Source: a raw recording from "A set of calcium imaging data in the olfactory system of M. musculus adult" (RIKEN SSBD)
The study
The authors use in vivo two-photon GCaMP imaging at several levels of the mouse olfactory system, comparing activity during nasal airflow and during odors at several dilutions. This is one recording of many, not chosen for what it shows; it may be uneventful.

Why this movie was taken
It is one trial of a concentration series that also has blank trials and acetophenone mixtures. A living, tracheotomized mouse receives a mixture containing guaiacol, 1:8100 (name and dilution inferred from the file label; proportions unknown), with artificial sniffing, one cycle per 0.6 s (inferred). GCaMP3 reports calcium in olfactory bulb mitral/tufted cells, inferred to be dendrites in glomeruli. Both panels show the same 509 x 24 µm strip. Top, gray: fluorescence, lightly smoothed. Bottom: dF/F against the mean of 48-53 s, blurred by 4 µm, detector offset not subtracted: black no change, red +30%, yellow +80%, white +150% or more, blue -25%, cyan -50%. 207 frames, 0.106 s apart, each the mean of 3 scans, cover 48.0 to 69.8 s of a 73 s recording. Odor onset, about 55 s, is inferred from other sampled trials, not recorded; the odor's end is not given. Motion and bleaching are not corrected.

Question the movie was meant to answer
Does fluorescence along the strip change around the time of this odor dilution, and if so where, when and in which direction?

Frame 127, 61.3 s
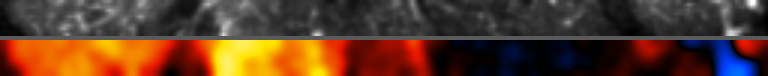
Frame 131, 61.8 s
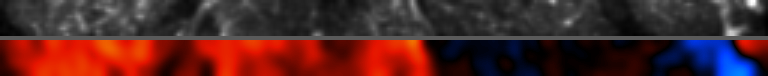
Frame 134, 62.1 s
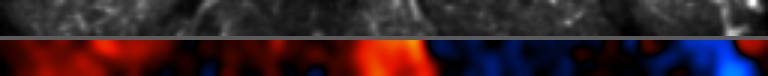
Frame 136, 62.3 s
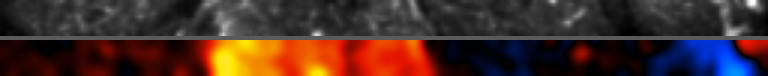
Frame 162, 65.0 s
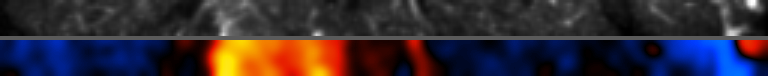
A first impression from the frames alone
Adjoining tufts rise to a smooth plateau without a sniff cycle exactly while their strong neighbor falls silent. This territory cycles between about 35 and 65% during odor. It falls to about 11% at 61.4 s, then climbs smoothly to about 35% while the strong territory decays to 5%, so their order reverses. It keeps the plateau through 62.3 s and fades to about 6% by 65.0 s, almost without breathing modulation, while its neighbor resumes large sniff-locked swings. One circuit area thus switches from breath-gated to tonic activity. Release from inhibition by the strong neighbor could start it, but the plateau barely changes when that neighbor returns, which argues against simple reciprocal inhibition. An intrinsic after-depolarization, persistent intraglomerular excitation or slow odor unbinding are guesses.

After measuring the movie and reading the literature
After odor, one bulb patch stops following sniffs
After an odor ended, one patch of mouse olfactory-bulb output dendrites rose to a smooth plateau and for about two seconds barely followed the sniff rhythm that its neighbor followed strongly; this was seen in all four odor trials (in one of them five seconds later) and not in the single no-odor trial, and as the plateau faded a weak sniff rhythm returned upside down in three of the four.

Each patch in this strip behaves like a separate territory of mitral/tufted dendrites (sharp borders; glomerular identity inferred). Odor seems to end near 61.3 s; stimulus times are not recorded, but the blank has matching transients at about 55.2 and 61.3 s.

The event is real. The territory beside the strongest one dips to about 0.1 at 61.46 s, climbs to 0.38 by 62.1 s as the strong one falls to 0.05, and fades to about 0.04 by 65 s. Its sniff swing on the plateau is 0.09 against 0.30 before odor, with a floor near 0.02, while its neighbor swings by 0.84 (gray panel). In this movie the swing is cut to a third, not lost.

It repeats in 4 of 4 odor trials and not in the one blank. In the other three odor trials the swing reaches the noise floor on the plateau. In both 1:900 trials the plateau is higher (0.65) and lasts to about 67 s; in the acetophenone 1:300 trial the territory falls silent during odor, stays so to about 65.5 s, then climbs to 0.43. All of this is one territory in one mouse, one trial per condition, with odor and dose partly confounded.

Two parts of the first interpretation fail. The neighbor's silence is not the trigger: in Guamix900 it is already low while this territory cycles on for a second, and in Acpmix300 both are silent together. And the plateau is not a lasting tonic mode: the swing is upright while activity rises, near zero at the top, and inverted while it falls (8 of 9 falling windows, 3 of 3 rising). This rule was found after looking, its windows are not independent, and the rising side rests mainly on one trial. One falling window fails.

A reading that fits, wholly inferred, is lingering odor thinned by each clean sniff, acting on a hump-shaped response: overdriven cells are silent, recover, pass a top where thinning has no effect, then decline. Slow inhibition or antagonism wearing off, or persistent discharge inside the glomerulus, are not excluded, because no sensory input or airflow was imaged. Processing is an unlikely cause, since both panels agree and the neighbor shows the sniff in the same frames.

Nearest opened paper: PMC8059884 reports tonic, respiration-uncoupled glutamate beside coupled glomeruli and prolonged post-odor signals; PMC13066794 reports persistent post-odor dendrite activity. What is left is the ordered sequence with inversion and its delay at high dose. The probable source, Iwata et al. 2017 (cited), and Matsumoto 2009 could not be read, so prior description is quite possible.

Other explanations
1. Persistent mitral/tufted or intraglomerular discharge. FOR: smooth plateau; mitral responses outlasting sensory input are published (PMC6597857). AGAINST: re-rise after a dip, 5 s delayed start at Acpmix300, inverted swing. 0.2.
2. Release from inhibition by S. FOR: timing in the main movie; A's remnant is about 130-160 deg from S during decline in 3 trials. AGAINST: in Guamix900 S is under 0.25 from 60.7 s while A cycles on to about 61.9 s; in Acpmix300 both are silent at 60.5-62.4 s and A later rises while S is at 0.8-1.0 with A's swing in phase with S; in both 1:900 trials A stays near 0.6 as S returns. 0.05.
3. Slower or wider inhibition, or antagonism inside the mixture, wearing off. FOR: same slow time course possible; would also explain inverted swing if inhibition is sniff-locked. AGAINST: territory N, which stops with odor in the 1:900 trials, barely responds in the main movie (0.09) yet the plateau occurs. 0.2.
4. Artefact of motion, focus, bleed, decay or processing. AGAINST: 4 of 4 odor trials, both panels, blank negative, sharp borders. 0.05.
5. Sniff stopped. Rejected: S stays locked at 1.67 Hz.

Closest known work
NEAREST OPENED: PMC8059884 (passages), glutamate imaging on mitral/tufted dendrites. Same: tonic glutamate without respiratory coupling beside coupled glomeruli; prolonged increases returning slowly after odor; concentration changes adaptation and the tonic component. Left as new: the within-trial sequence after odor (dip or silence, smooth top, inverted weak swing on decline) and its delay at high dose.
PMC13066794 (opened): persistent OFF responses in mitral/tufted glomerular dendrites, anticorrelated with ON. Here the same territory is ON and post-odor active; no respiratory analysis in passages read.
PMC6597857 (opened): mitral excitation outlasting sensory input, single sniffs.
PMC3578271 (opened): OFF responses in 3% of juxtaglomerular cells and 2% of glomerular regions.
PMC3432043 (opened): non-synchronized mitral discharge patterns, not a post-odor switch.
PMC6397952, PMC7335155 (opened): concentration-change cells; antagonism (no match on offset or rebound).
NOT OPENED, leads from citations only: Matsumoto 2009 'Odor-induced persistent discharge of mitral cells in the mouse olfactory bulb' (may be closest), Lecoq 2009, Patterson 2013 odor afterimage (a check failed).

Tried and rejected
Indicator decay (A re-rises). In-phase bleed from S (A nearly flat while S swings). Hidden cancelling halves of A (both nearly flat). Lateral motion, frame repeats, saturation. Focus change: A's pattern on the plateau matches odor at r 0.96, 0.90, 0.94 in the three trials with an early plateau; small focus changes are not excluded, and r to pre-odor falls to 0.69 in Guamix900. Excerpting or averaging: 0.106 s frames sample the 0.6 s sniff about 5.7 times and S shows it in the same frames; the 4 um blur and colour scale do not matter because the gray panel agrees; 8-bit video and unsubtracted offset make amplitudes approximate. Detrending order 3 or 5 gives the same swings. My own first reading of a sustained tonic state was rejected by checks: swing regrows to 0.20 of a 0.27 baseline in Guamix900 while A is still raised, and reaches 0.18 during the Acpmix300 rise. Ten literature searches did not find the source paper.

